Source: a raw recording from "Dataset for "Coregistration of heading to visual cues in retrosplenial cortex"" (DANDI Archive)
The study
The authors image calcium activity in posterior dysgranular retrosplenial cortex of awake head-fixed mice inside a round, air-floated chamber with visual cues on its wall, to ask how this cortex aligns the sense of heading with visual landmarks. Other recordings image axons arriving in this cortex, or use other ways of changing heading.

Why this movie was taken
It is one of many recordings of local excitatory neurons while a motor turns the chamber (wall and floor) around the mouse. The adult female expresses GCaMP6s in excitatory neurons (Slc17a7-Cre transgenic); brightening reports calcium rises from firing. Single panel, two-photon fluorescence in grey, 1.63 µm per pixel, field about 780 µm wide. The clip covers 0 to 59.6 s of the first rotation block, lit according to the protocol, in 150 frames about 0.4 s apart, each averaging 4 raw frames (timed at 10 raw frames/s as in the paper; the file states about 20). Heading starts at 317 degrees; full turns end at 18.6, 37.4 and 55.9 s. Cue positions are not recorded. Sideways motion is corrected, but focus shifts remain; light smoothing, fixed contrast, no bleaching correction. The picture may be rotated or mirrored.

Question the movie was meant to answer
Does the activity of individual neurons change as the chamber turns, and does any change relate to heading from one turn to the next?

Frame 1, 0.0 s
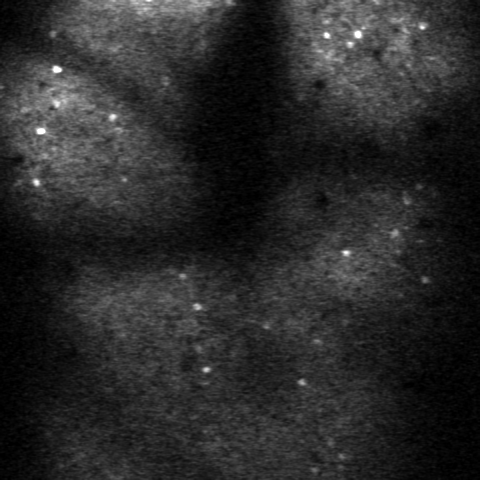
The tissue is retrosplenial cortex, where excitatory neurons combine visual input with head-direction signals that, from other work, arrive largely through the anterior thalamus. When one of these neurons fires, calcium enters and GCaMP6s brightens within a fraction of a second, then fades over a second or more, so each flash is a smeared record of a spike burst. The mouse's head is fixed, so turning the chamber moves landmarks and floor past it with no matching vestibular rotation signal. A neuron tied to these cues should fire at the same chamber heading on each turn, about every 18.6 s.

At the start, roughly twenty compact spots, about 10–15 µm across and so the size of cell bodies, stand out from a diffuse glow that is probably neuropil, the mesh of labelled dendrites and axons. The brightest cells lie in two well-lit patches, including the one enlarged. Broad, branching dark bands between the patches are probably shadows of surface blood vessels, which hide neurons rather than mark silent ones; small dark holes may be penetrating vessels or unlabelled cell bodies. One frame cannot separate firing from high resting fluorescence, so no heading preference can be read yet.

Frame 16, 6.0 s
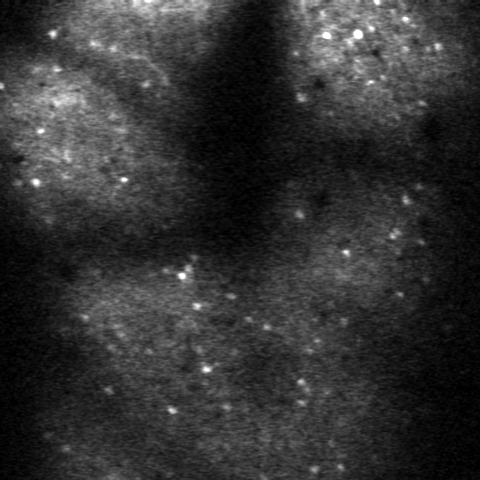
The neurons hand activity from one set to another as the chamber covers about the first third of a turn, and then the tissue slips briefly in depth. In the left-hand patch, two cells bright at the start fade within about 2–3 s, a decay that fits GCaMP6s after a burst ends. The network is sparsest near 3 s, when a few other cells, including two in the lower and right-hand tissue, brighten for a second or two.

From about 4 s a different set of cells appears across the patches, peaking near 5.2 s, while the steady left-hand cells and small dark holes almost vanish. Both are back by 6.0 s. GCaMP6s cannot clear and refill that fast, and firing cannot hide holes, so the tissue probably moved through the imaging plane, perhaps as the mouse shifted its posture. On return the neuropil glows more, and a thin curved process, probably a dendrite or axon, is visible. That glow may be calcium driven by movement or arousal, or a slightly different depth.

The staggered timing before the shift fits cells that prefer different headings, but only recurrence near 18.6 s later would favour heading.

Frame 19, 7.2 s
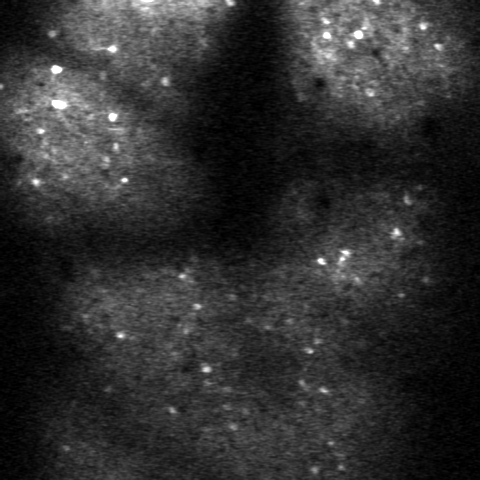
A new group of neurons takes over while the broad activation seen at 6 s starts to subside. In the left-hand patch, three cells that barely stood out from the neuropil brighten strongly by 6.4 s and stay bright to 7.2 s. That fits spike bursts starting nearly together, though GCaMP6s decays too slowly to show whether firing continues. In the right-hand tissue, two cells beside an already active one join over 6.4–7.2 s. Meanwhile several cells in the lower tissue fade, and the neuropil there dims.

Opposite changes in different cells argue against one uniform arousal signal, and fit neurons with different inputs or preferred headings. A small focus shift may contribute, since the thin process disappears just as the three cells appear, but two neighbouring cells hold their place and much of their brightness. If heading drives the three cells, they should fire again near 25 s.

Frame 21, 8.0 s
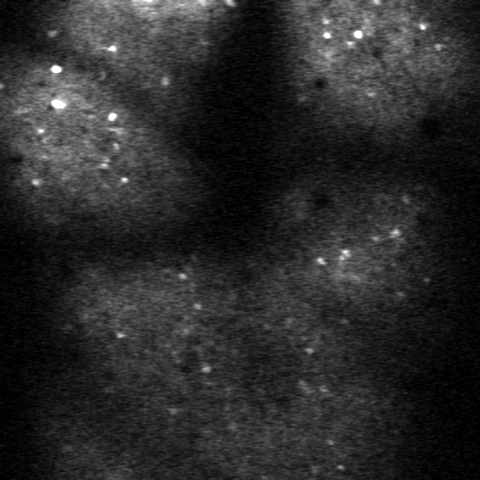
The shared brightening that followed the tissue's return to focus at 6.0 s is now dying away in most of the network, leaving a smaller set of neurons with high calcium. Over 0.8 s, many cells in the lower tissue and several in the upper right-hand patch dim step by step, and the neuropil around them dims too. A gradual, shared fall fits fewer spikes, with calcium being pumped out and GCaMP6s slowly releasing what it had bound.

The brightest left-hand cells barely change, so they are probably still firing or carry a larger calcium load, though they are bright enough to saturate the display and hide a modest decline. In the right-hand tissue the active cluster weakens while one faint neighbour appears at 7.6 s and persists, perhaps a weak new burst.

The dark holes keep their pattern, so most of this fading is probably calcium, although the last of the refocusing may contribute. So many cells fading together revives arousal or movement as an explanation: the mouse may have moved as the tissue shifted near 5 s. Heading remains untested before the first turn ends.

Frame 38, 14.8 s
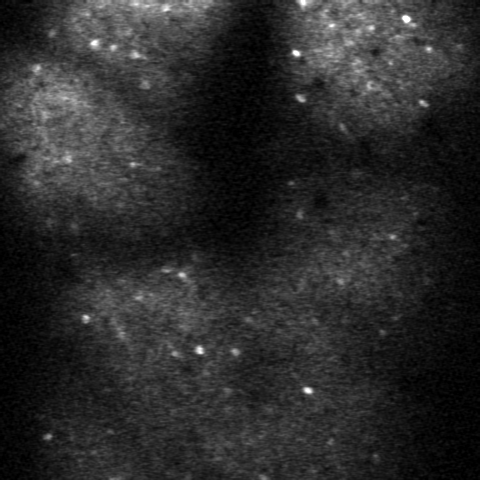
Through 13.6 s the left-hand neurons pass activity along in sequence. The three cells that lit up near 6.4 s decline slowly and are nearly gone by 13.6 s. A neighbour already dim at 8 s peaks around 9–11 s as they fall, and another, deeper in the patch, peaks near 13.6 s. In the lower tissue, one cell brightens at 11.2 s and an adjacent one brightens as it fades, though the second keeps rising with the shift below and may owe part of this to depth. Such staggered peaks in fixed cells would suit different preferred headings, but also unrelated bursts; recurrence near 28–30 s and 32 s would support heading.

From about 13.6 s the tissue slides out of the imaging plane, going furthest by 14.8 s. A saturated upper-right cell disappears within 1.2 s, faster than GCaMP6s should decay, the left patch loses its dark holes, and new cells appear across patches. Many of these are the cells that appeared near 5.2 s, so the tissue has probably reached the same depth as then. The two shifts come at headings about half a turn apart, so one chamber position cannot be driving both.

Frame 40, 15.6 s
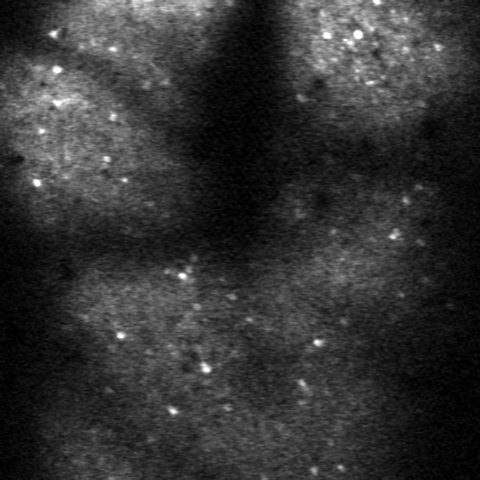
The tissue has probably moved again relative to the imaging plane, swapping one set of neurons for another, so most of this change is not firing. Through 15.2 s nearly the same cells remain as at 14.8 s. By 15.6 s about seven bright cells and the small dark holes have reappeared together in the left-hand patch, while several cells in the upper-right and lower tissue vanish. GCaMP6s cannot clear that fast, and firing would not bring back holes. A brief brain movement as the mouse braced or stepped is a plausible cause, though the animal is not visible. A saturated upper-right cell is probably the one lost by 14.8 s, which supports the focus explanation.

Real activity is best sought in cells that hold their place: one at the top edge of the lower tissue brightens over both steps, and one in the right-hand tissue mainly by 15.6 s. Either may be firing, but depth change could do the same. The gap near 14.8–15.2 s should not be read as silence when later turns are compared.

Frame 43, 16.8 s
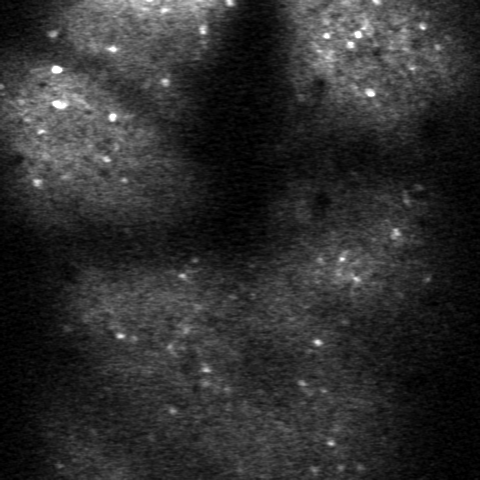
The left-hand neurons are probably starting new firing just after the tissue has returned to the imaging plane. Three of them, already visible at 15.6 s, brighten sharply by 16.0 s and stay bright to 16.8 s, a fast rise and sustained signal that fit spike bursts. They sit where the three cells that lit up near 6.4 s sat, and both times they rose within about a second of the tissue coming back into focus, yet the chamber has turned by about half a turn in between. Movement or arousal is therefore a likelier shared trigger than heading. A cell at the patch's lower edge fades as they rise, and dark holes persist, which argues against a shared brightness change. Still, the middle cell changes from streaked to oval, so refocusing may contribute.

In the lower tissue, the top-edge cell and two others dim stepwise, slowly enough for GCaMP6s decay, while another neuron stays bright. New cells emerge in the upper-right and right-hand tissue at different steps, but several faint ones vanish and neighbours change shape, so activity and depth cannot be separated there.

If heading drives the left-hand trio, it should brighten again near 35 s; if movement does, it should follow the next shift in focus.

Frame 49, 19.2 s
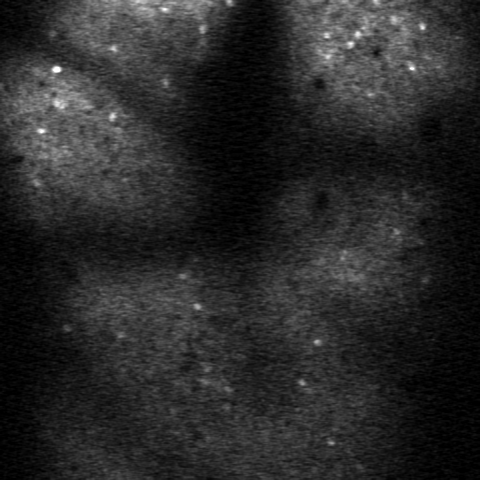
Most neurons active at 16.8 s are letting their calcium fall, while a few others start to fire as the chamber passes its starting heading at 18.6 s. In the left-hand trio, the top cell stays saturated, so it is probably still firing or heavily loaded. The other two dim unevenly, and the middle one drops sharply only after 18.8 s. That last step is fast for GCaMP6s, so a small focus shift probably adds to it.

Their smaller neighbour brightens by 17.6 s and holds through 19.2 s, and in the lower tissue a new cell appears at 18.0 s and strengthens by 18.8 s. In the upper-right tissue, one cell fades stepwise while a faint neighbour brightens. Because several large dark holes stay in place, these opposite changes are better candidates for real firing than the jumps near 15 s.

This is the first revisited heading, but a new burst here shows no tuning by itself; these late risers should fire again near 36–37 s.

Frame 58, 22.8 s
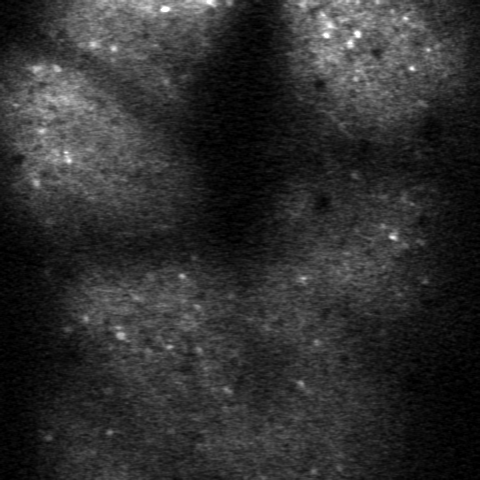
The left-hand neurons hand off firing one at a time, then many cells across the network brighten together. The trio's saturated top cell fades over about 2 s, as expected when a burst ends. Below it, another cell brightens to a peak near 20.4–20.8 s, briefly with a thin process beside it, probably its own dendrite filling with calcium, and dims by 22.4 s. A third, deeper in the patch, appears at 21.6 s and strengthens. In the lower tissue, two neurons brighten by 20.4 s and fade by 21.6 s. Fixed dark holes up to then make these rises and falls good candidates for firing.

From 22.4 s, cells emerge in the lower, right-hand and upper-right tissue, with a thin process appearing in the upper right. Some are cells that appeared in the shifts near 5.2 and 14.8 s, so the tissue has probably made a smaller move in the same direction, and the last dimming and strengthening in the left patch may be partly depth. It comes 4 s into the turn, close to the first turn's early shift, but that turn had another at 14.8 s, so a fixed link to heading is doubtful. No individual neuron has yet been shown to repeat.

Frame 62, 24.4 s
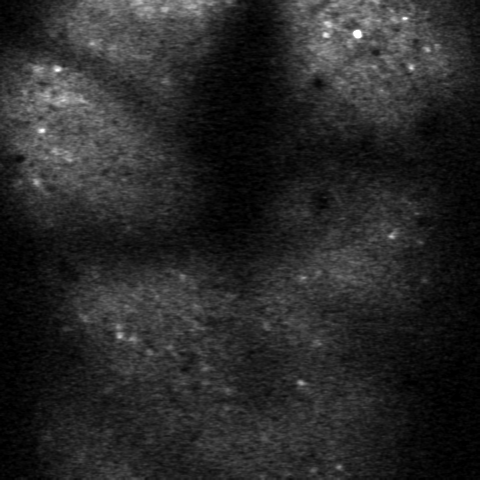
A focus shift probably begins this interval, and after it a few neurons keep high calcium while the broad rise seen at 22.8 s subsides. By 23.2 s three left-hand cells, at the patch's top, middle and lower edge, brighten together as dark holes sharpen beside them, while a bright cell in the tissue above largely disappears too fast for GCaMP6s decay.

Over the next 1.2 s the holes mostly stay put, so slower changes are better evidence of firing. The top and middle cells remain bright, the lower one fades, and a neighbouring cluster dims gradually, as after a burst. In the upper-right tissue, one neuron brightens to saturation by 24.4 s while its neighbours fade or hold, which suggests continued firing.

The lower neuropil dims at headings where it was rising on the first turn, so the broad rise does not simply follow heading. Only the top cell belongs to the earlier trio; the other two are dim, and the prediction for 25 s is still untested. The upper-right neuron was also saturated through most of the first turn, so its brightness says little about heading.

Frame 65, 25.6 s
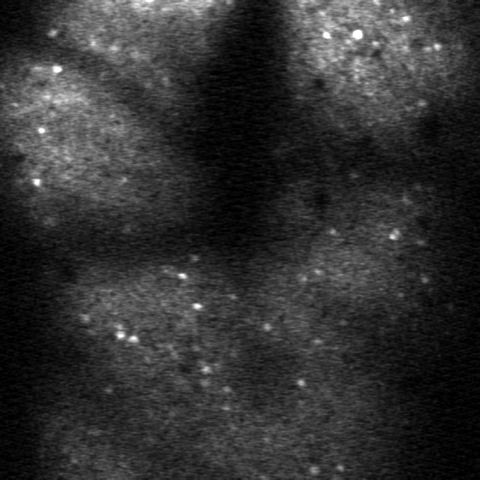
The tissue probably moves out of the imaging plane and comes most of the way back, so the largest changes here are not firing. The left-hand top and middle cells dim by 24.8 s and, with the saturated upper-right neuron, are gone at 25.2 s as dark holes blur and other cells appear, many of them the ones seen near 14.8 s. All three reappear at 25.6 s, a loss and return too fast for GCaMP6s. A brief brain movement, perhaps from a postural adjustment, could cause this.

Compared with 24.4 s, the left patch's lower-edge cell and an adjacent pair in the lower tissue are brighter, and another lower-tissue neuron is newly bright. They may have fired during the excursion, but the holes have not fully sharpened, so a slightly different depth is equally plausible.

The 25 s recurrence test is therefore inconclusive: of the three cells concerned, the top one was already bright by 23.2 s, and the other two are still weak at 25.6 s, after the plane was lost at the critical moment. The upper-right neuron's earlier brightening may also be partly depth.

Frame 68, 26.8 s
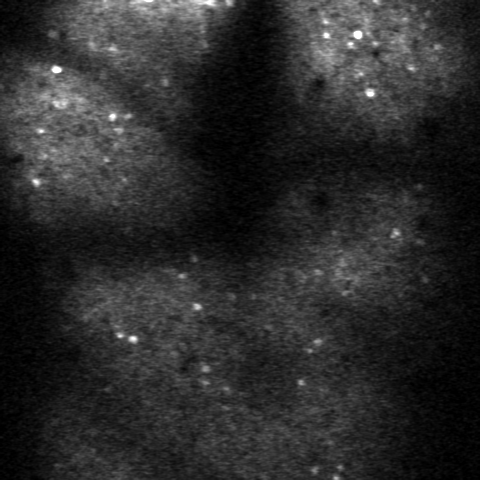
The tissue probably finishes settling back into the imaging plane by 26.0 s, and calcium then falls in several neurons while others hold theirs. In that first step, cells on the inner side of the left patch and one in the upper-right tissue appear just as dark holes sharpen, so their onset cannot be dated as firing.

Over the next 0.8 s, with most holes in place, the left patch's middle and lower-edge cells dim, and a cell between the top and middle ones fades to a ring, perhaps as its unlabelled nucleus shows. The saturated top cell and the brightest inner cell barely change. In the lower tissue, one of the adjacent pair loses more signal than its neighbour. Such uneven decline suits separate bursts ending, although the lower neuropil also dims, so a slight depth drift may contribute.

The top, ring-like and brightest inner cells are the trio that lit up after the tissue returned at 6.0 and 15.6 s. All three are bright again within a second of the 25 s heading prediction, but once more straight after a return to focus, so movement explains their three appearances better than heading.

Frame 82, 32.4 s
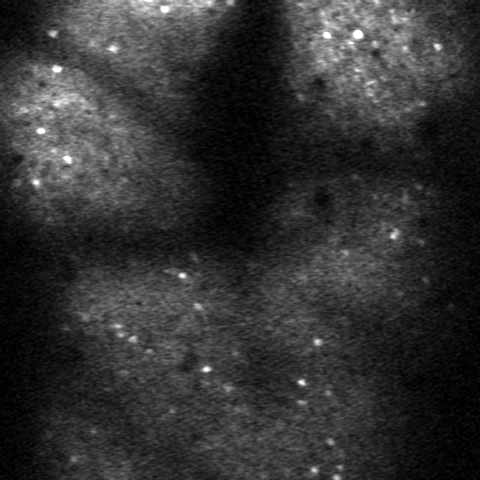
One left-hand neuron fires while most of the network goes quiet. Its neighbours at the top and lower edge of the patch and on its inner side fade over 2–4 s to near the neuropil level by 30.4 s, and the lower-tissue pair dims too. Meanwhile this deeper cell appears by about 29 s and is near saturation by 30.4 s, holding to 32 s. A rise in one fixed cell while others decay, with dark holes still visible, fits a real burst.

It sits where the deep cell that peaked at 13.6 s sat, and its plateau runs up to the predicted 32 s. This is the first plausible heading repeat, but the cell also brightened near 22.4 s, and two turns cannot exclude chance.

At 31.6–32.0 s the tissue slips out of the plane once more: the holes blur, the middle cell drops, and cells from the earlier shifts appear. By 32.4 s the top, middle and lower-edge cells return together, along with many in the lower and upper tissue, so depth explains most of that step. This shift comes 13–14 s into the turn, near the first turn's at 14.8 s, but others came about 4–7 s into a turn, so the movement is not tied to one heading.

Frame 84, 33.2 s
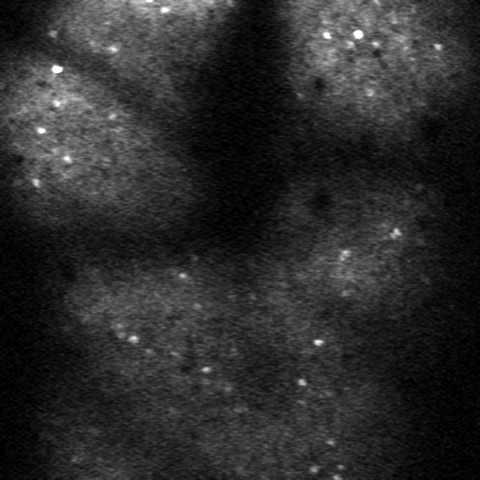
The neurons go separate ways after the shared reappearance at 32.4 s, with new firing in some as calcium falls in others. The left patch's top cell grows brighter by 32.8 s and stays saturated, while a neighbour just below it rises from the neuropil and persists, which fits spike bursts. The deeper cell dims step by step, as expected when its burst ends and GCaMP6s releases calcium, and the lower-edge cell fades too.

In the lower tissue, one neuron brightens by 32.8 s and holds while several others dim. In the right-hand tissue, a faint cell strengthens over both steps. The larger dark holes mostly stay put, so these opposite changes are better evidence of firing than the previous rise. Still, a slight depth drift probably contributes, since a small lower-tissue hole shrinks and some right-hand cells change shape.

The top cell's rise comes about 2 s before the 35 s prediction. Its brightness then would be only weak support for heading, because slow GCaMP6s decay could carry the signal forward.

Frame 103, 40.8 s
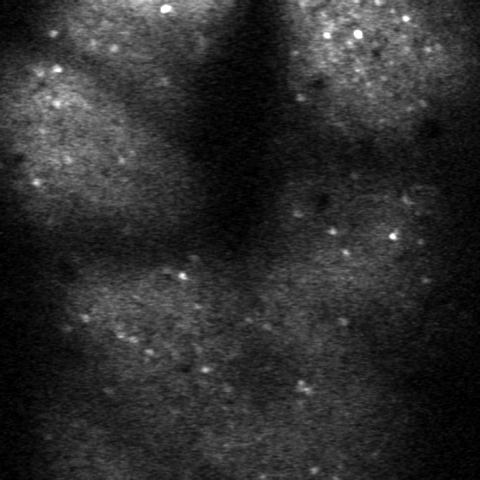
The tissue leaves and re-enters the imaging plane twice, while a few neurons change gradually enough to suggest real firing. In the right-hand tissue, a lobed cluster gives way to one compact bright cell by 35.6 s, returns by 37.6 s and is replaced again by 39.6 s, as an upper-right neuron disappears, returns and fades in step. The dark holes blur most at 36.4 and 40.4 s, when cells from earlier shifts reappear. These moments fall about 18 s and 3 s into their turns, so the shifts are not turn-locked.

A neuron beside the cluster behaves differently, emerging by 36.4 s and strengthening from 38.4 to 39.6 s across these depths, so it is a better candidate for firing. It was dark at the same headings early in the first two turns, which argues against heading as the cause. A lower-tissue cell fades steadily from 33.2 s, as after a burst. The left patch's top cell stays bright apart from a dip at 36.4 s, but its two partners in the trio are weak near 35 s, so that heading prediction fails.

Many lower-tissue neurons brighten together at 36.8 s, as the tissue returns, and dim by 38.4 s. Depth or arousal explains this better than heading; the 36–37 s test of single cells is inconclusive.

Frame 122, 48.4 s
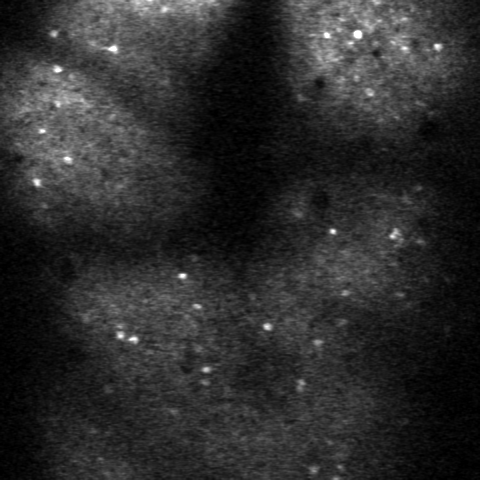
At least two neurons probably fire real bursts while the tissue keeps moving between depths. From 40.8 to 42.0 s the right-hand compact cell gives way to the lobed cluster, and from 47.2 to 48.4 s the same swap recurs as the lower-tissue pair brightens again. The left patch's top cell nearly vanishes at 47.2 s and is back by 48.0 s, fast for GCaMP6s, as dark holes blur and return.

Comparing similar depths helps. A cell in the lower part of the left patch is faint at 40.8 and 42.0 s, bright by 46.0 s, saturated at 47.2 s and still bright at 48.4 s. A neuron between the lower and right-hand tissue peaks sharply at 46.0 s and also ends brighter than at 42.0 s. Depth alone explains neither well.

The left cell holds the position of the earlier deep one. Its present peak comes about 3 s before the roughly 50.5 s predicted, and it also brightened briefly near 43.6 s, so its main bursts fall in the same broad part of each turn rather than at one heading. An upper-right neuron in the position of the one bright at 24.4 s stays high almost throughout, so it too gives no heading test.

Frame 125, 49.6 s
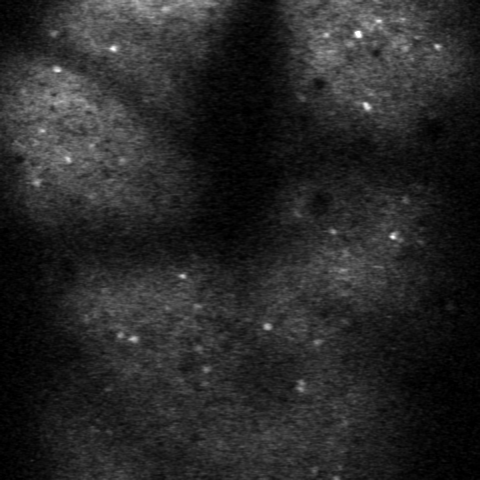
One neuron at the lower border of the upper-right tissue probably starts a spike burst while calcium falls across much of the network. The cell is absent at 48.8 s, faint at 49.2 s and bright by 49.6 s, a rise fast enough for GCaMP6s. Its neighbour just above fades as it appears, so a small depth shift could instead be swapping the two, although the larger dark holes there persist.

In the lower tissue, the adjacent pair and the top-edge cell dim unevenly over about a second, as after bursts, while the neuron bordering the right-hand tissue declines least. A compact right-hand cell loses most of its signal by 48.8 s, fast for GCaMP6s, and small holes sharpen in the left patch by 49.6 s, so depth drift probably contributes.

The lower left-patch cells also fade towards the 50.5 s prediction, weakening that heading reading further. The new burst comes 12 s into the turn; the same spot was dark at that heading in both earlier turns, so it is not a consistent heading response.

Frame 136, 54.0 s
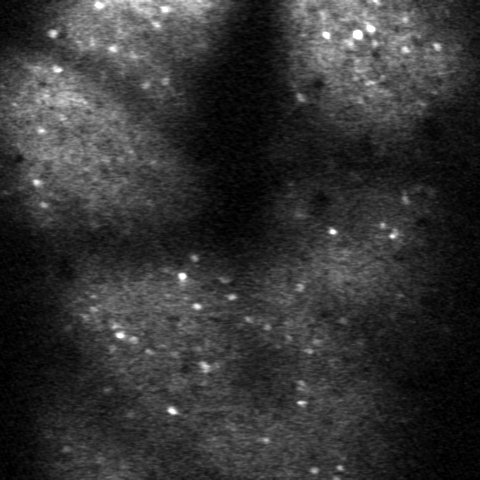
Left-hand neurons finish short bursts, then the tissue probably shifts depth as many other cells come into view. One inner cell brightens by 50.4 s and fades over about 1.5 s while dark holes persist, and the neuron between the lower and right-hand tissue also peaks then and declines gradually. The inner cell lies roughly 90 µm from the earlier deep neuron, which is itself fading, so its peak near 50.5 s does not meet that prediction.

From about 51 s the tissue slides out of the plane. By 53.2 s the left holes blur and the patch's edge cells almost vanish, but they return at 54.0 s, too fast for GCaMP6s clearance. The lower tissue's top-edge cell brightens from about 51.6 s and holds through this excursion, but it also rose during the shifts near 5 and 15 s, so depth explains it as well as firing does. One member of the adjacent pair brightens less evenly and may be firing.

The tissue has now returned to the plane, with a broad brightening, eight times clearly and once partially, at moments scattered from about 4 to 18 s into a turn. Chamber heading therefore does not set these events; spontaneous movement is more likely.

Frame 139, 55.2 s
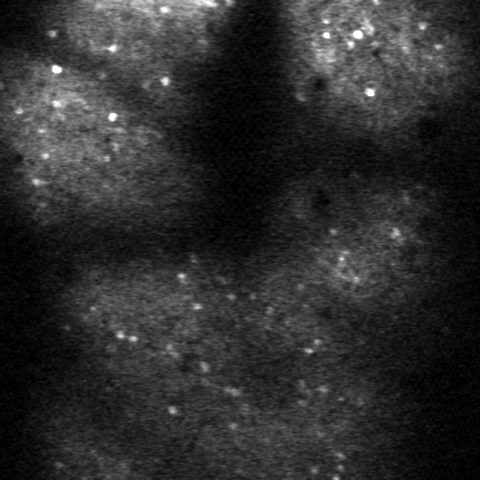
The tissue probably completes its return to the imaging plane by 54.4 s, after which a few neurons stay bright as many others lose calcium. In that single step the left patch's top cell brightens and an inner cell jumps to saturation, while small cells appear around them and in the right-hand tissue. So many simultaneous arrivals suggest depth, and the recovery at 54.0 s was only partial. Both left-hand cells belong to the trio that was bright after the returns at 6.0, 15.6 and 25.6 s, and they stay high once the holes are back, so movement-linked firing may also contribute.

The slower changes are better candidates for firing. One neuron low in the upper-right tissue emerges at 54.4 s and strengthens through 55.2 s beside steady, larger dark holes, which fits a burst, although it has brightened after most earlier returns too. Several lower-tissue cells and the compact right-hand neuron dim stepwise, as after bursts, though continuing drift could contribute.

The left patch's top cell has now been bright late in all three turns, but it brightens after every return to focus and is often bright early in turns, so this is not evidence for heading.

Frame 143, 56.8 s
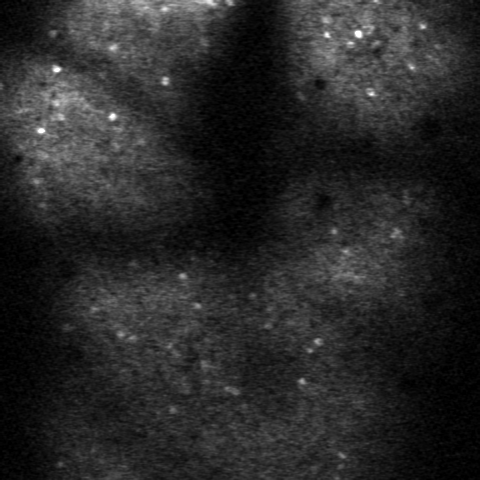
One left-hand neuron, and probably one in the lower tissue, start bursts as the chamber completes its third turn at 55.9 s, while calcium falls in many others. The left-hand cell is only faintly visible at 55.6 s, brightens at 56.0 s and stays very bright through 56.8 s. The lower-tissue cell emerges at 56.0 s and strengthens by 56.4 s. The left patch's lower-edge cells, the adjacent lower-tissue pair and the upper-right neuron that rose by 55.2 s all dim stepwise. For that last neuron, the gradual fall supports the burst reading.

Large dark holes stay in place, but one sharpens at the left patch's outer edge and the neuropil shifts slightly, so depth drift probably contributes to the shared dimming.

The left-hand cell is the trio's small neighbour that also rose at 17.6 s, at a roughly similar heading. But it was bright for long stretches at other headings, such as 8–12 and 26–31 s, so it is not narrowly tuned. The lower-tissue cell is probably not the one that strengthened at 18.0–18.8 s. The 36–37 s test was inconclusive, so no heading repeat is established.

